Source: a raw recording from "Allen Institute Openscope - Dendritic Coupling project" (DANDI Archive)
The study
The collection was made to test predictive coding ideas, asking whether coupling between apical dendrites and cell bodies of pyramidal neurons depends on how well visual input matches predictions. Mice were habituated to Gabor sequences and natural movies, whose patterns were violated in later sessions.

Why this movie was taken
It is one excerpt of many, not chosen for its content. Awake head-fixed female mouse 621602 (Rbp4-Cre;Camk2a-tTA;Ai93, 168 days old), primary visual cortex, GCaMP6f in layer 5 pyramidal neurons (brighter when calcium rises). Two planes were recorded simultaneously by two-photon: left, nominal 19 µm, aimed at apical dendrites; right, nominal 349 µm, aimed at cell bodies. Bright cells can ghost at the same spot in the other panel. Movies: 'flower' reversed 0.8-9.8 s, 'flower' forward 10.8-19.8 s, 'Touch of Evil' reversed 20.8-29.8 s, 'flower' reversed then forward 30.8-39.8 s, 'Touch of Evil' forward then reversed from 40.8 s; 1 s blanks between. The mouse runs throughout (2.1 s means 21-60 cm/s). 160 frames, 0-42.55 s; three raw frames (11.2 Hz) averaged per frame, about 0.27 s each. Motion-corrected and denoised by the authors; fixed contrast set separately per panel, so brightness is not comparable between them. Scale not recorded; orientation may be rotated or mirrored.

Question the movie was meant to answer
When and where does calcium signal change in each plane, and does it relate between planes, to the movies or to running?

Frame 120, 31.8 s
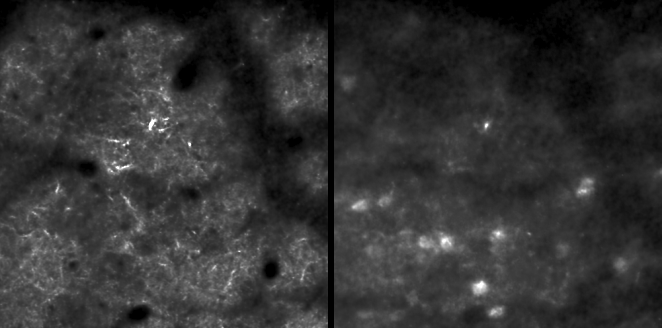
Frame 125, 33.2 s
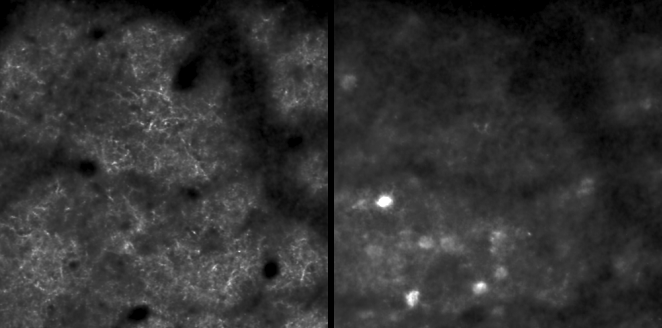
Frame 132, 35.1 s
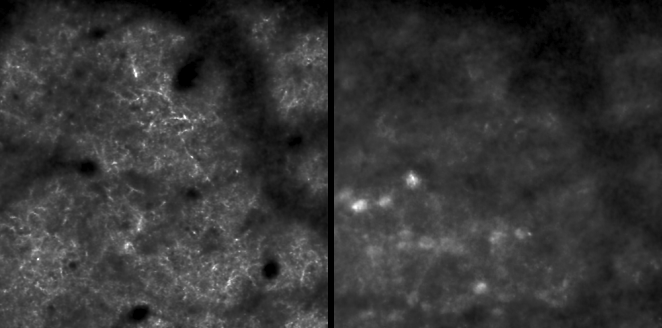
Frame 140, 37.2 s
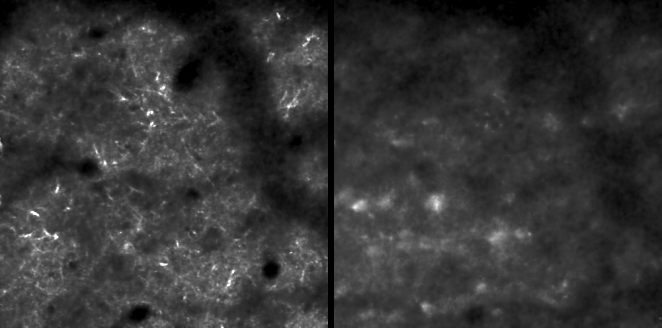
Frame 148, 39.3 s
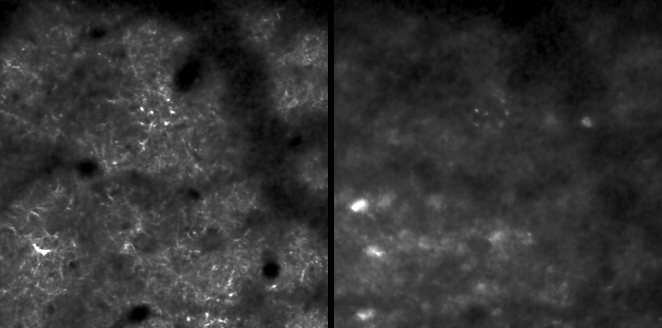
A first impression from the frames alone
A soma fires twice, almost symmetrically about the probable reversed-to-forward switch, as a scene-selective cell would. Seen: the far-side soma peaks at about 34.5-34.8 s, dims, then peaks at 36.1-36.4 s. The midpoint is about 35.3-35.6 s, just after the probable switch near 35.3 s. By position it is also the ring-shaped soma lit at about 12.0-12.3 s, early in forward flower. Inference: a scene near the start of flower, passed once backward and once forward, would give this mirrored pair plus a short visual latency. The notes treated the two peaks as separate events. The switch time and playback speed are not documented, and no clear mirrored response is evident in the first reversed flower movie.

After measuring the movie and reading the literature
One cell's twin flashes look like chance
One deep cell in the mouse visual cortex really did light up twice around the presumed moment when a film switched from backward to forward, but the timing disagrees with its response to the ordinary forward film, no flash was seen when the whole film ran backward, and equally symmetric signals are common by chance.

The decisive tests come first: the frame order of the hybrid film and repeat trials for this cell. Neither was available. The tests that could be run mostly went against the scene interpretation.

A cell that likes one scene should fire whenever that scene passes, so a film running backward and then forward through it could give a mirrored pair. The first reader proposed this for one layer 5 soma.

The events are real. The soma peaks at 34.58 and 36.21 s, and at 12.38 s in forward flower, far above noise. Event images overlap at r = 0.85-0.92; a touching soma has separate events at 7.8 and 39.9 s. Image shift is negligible, and averaging three raw frames blurs timing by only about 0.27 s. The dip is incomplete and the second peak 2.5 times larger.

The scene interpretation struggles on timing. A switch at 35.3 s leaves 0.10 s of total lag from the peaks and -0.22 s from the half-rises, and misses the forward-flower response by about 0.7 s. Moving the switch to 34.6 s repairs this, but three free values then fit three times. Either way, reversed flower should evoke a response at 9.1-9.75 s, where the trace is flat. One silent trial does not exclude an unreliable cell.

Chance suffices. After allowing for the choice of axis, the mirror symmetry has p = 0.12-0.14; a single axis had given 0.041 uncorrected. Eleven of 94 sources are as symmetric as r = 0.9 in the hybrid, and 10, 14 and 5 of 94 in films without a switch. Across hybrid trials, 18 of 97 two-peak sources were centred, as random pairs would be; non-hybrid controls gave fewer, 4 of 45, which goes against my reading.

The presumed same cell showed no comparable transient in 1 of 1 flower forward-then-reversed trial at 166 days, when the mouse was still, and two large events during Gabor sequences at 165 days. In the other mouse, three reversed-then-forward trials gave 5 of 8, 1 of 3 and 0 of 8, with no repeated cell. The population alignment test lacked a positive control and is not counted.

The nearest paper opened, PMC8397750, reports sparse, gain-variable movie episodes in V1; no mirrored-pair report was found. Seen: three transients in one soma. Untested: their cause. Coincidence of sparse firing is my inference at about 75%, and applies to this cell only.

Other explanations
1. Scene-selective cell with an earlier switch: 34.63 s with 0.77 s lag from peaks, or 34.59 s with 0.48 s lag from half-rises. It fits all three times, but three free values fit three times, so the fit is no test. It also predicts the missing reversed-flower response; low gain on that single trial, when running was slower (27 against 50-59 cm/s), could hide it. About 10%.
2. Response to the switch or violation: could explain the second event, not the rise from about 33.7 s nor the 12 s event; no counterpart in the one forward-then-reversed flower trial of the presumed same cell, when the mouse was still. About 7%.
3. Running: speed bins (20) do not correlate with the trace, Spearman -0.03, p = 0.91. The 2.1 s bins cannot exclude brief arousal effects. About 5%.
4. Motion, ghosting or neighbour contamination: see observation details. About 3%.

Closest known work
Nearest opened: PMC8397750 (passages), mouse V1 excitatory neurons with sparse, time-locked episodes to repeated natural movies and unstable gain across weeks. Same: sparse movie episodes. Differs: no reversed playback in the passages read. What would be left as new is a direction-independent mirrored pair in one cell, which is not supported here.
PMC10860604 (opened, passages): somata and apical dendrites with violating stimuli, but Gabors and moving squares, not reversed films.
PMC13537764 (opened by keyword, no match).
Abstract only: PMC10192216 (related dataset), PMC10619982 (movie-fields), PMC6974354 (layer 5 somato-dendritic coupling).

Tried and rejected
Population alignment of forward flower with the hybrid second half gave -0.107 against a null of -0.103 +/- 0.068; but two repeats of one hybrid movie in the other mouse did not match either (-0.12, -0.09; null mean -0.11), so there was no working positive control and the negative carries no weight. The population mirror scan is likewise set aside.
A first pair-detector (20% prominence) missed the target and was discarded. At 8% it finds the target, the only 1 of 11 two-peak sources in the main hybrid with a midpoint -0.1 to +0.8 s from centre. All hybrid trials: 18 of 97 (19%), against 18% for random pairs. Against my reading, non-hybrid controls gave fewer, 4 of 45 (9%), and one flower hybrid trial gave 5 of 8; the repeat gave 1 of 3 with no shared cell and a third 0 of 8. These sources are not independent.
Missing tests: stimulus frame order, repeat trials, behaviour finer than 2.1 s. Identity across days rests on image registration (r = 0.62), not the authors' matching.

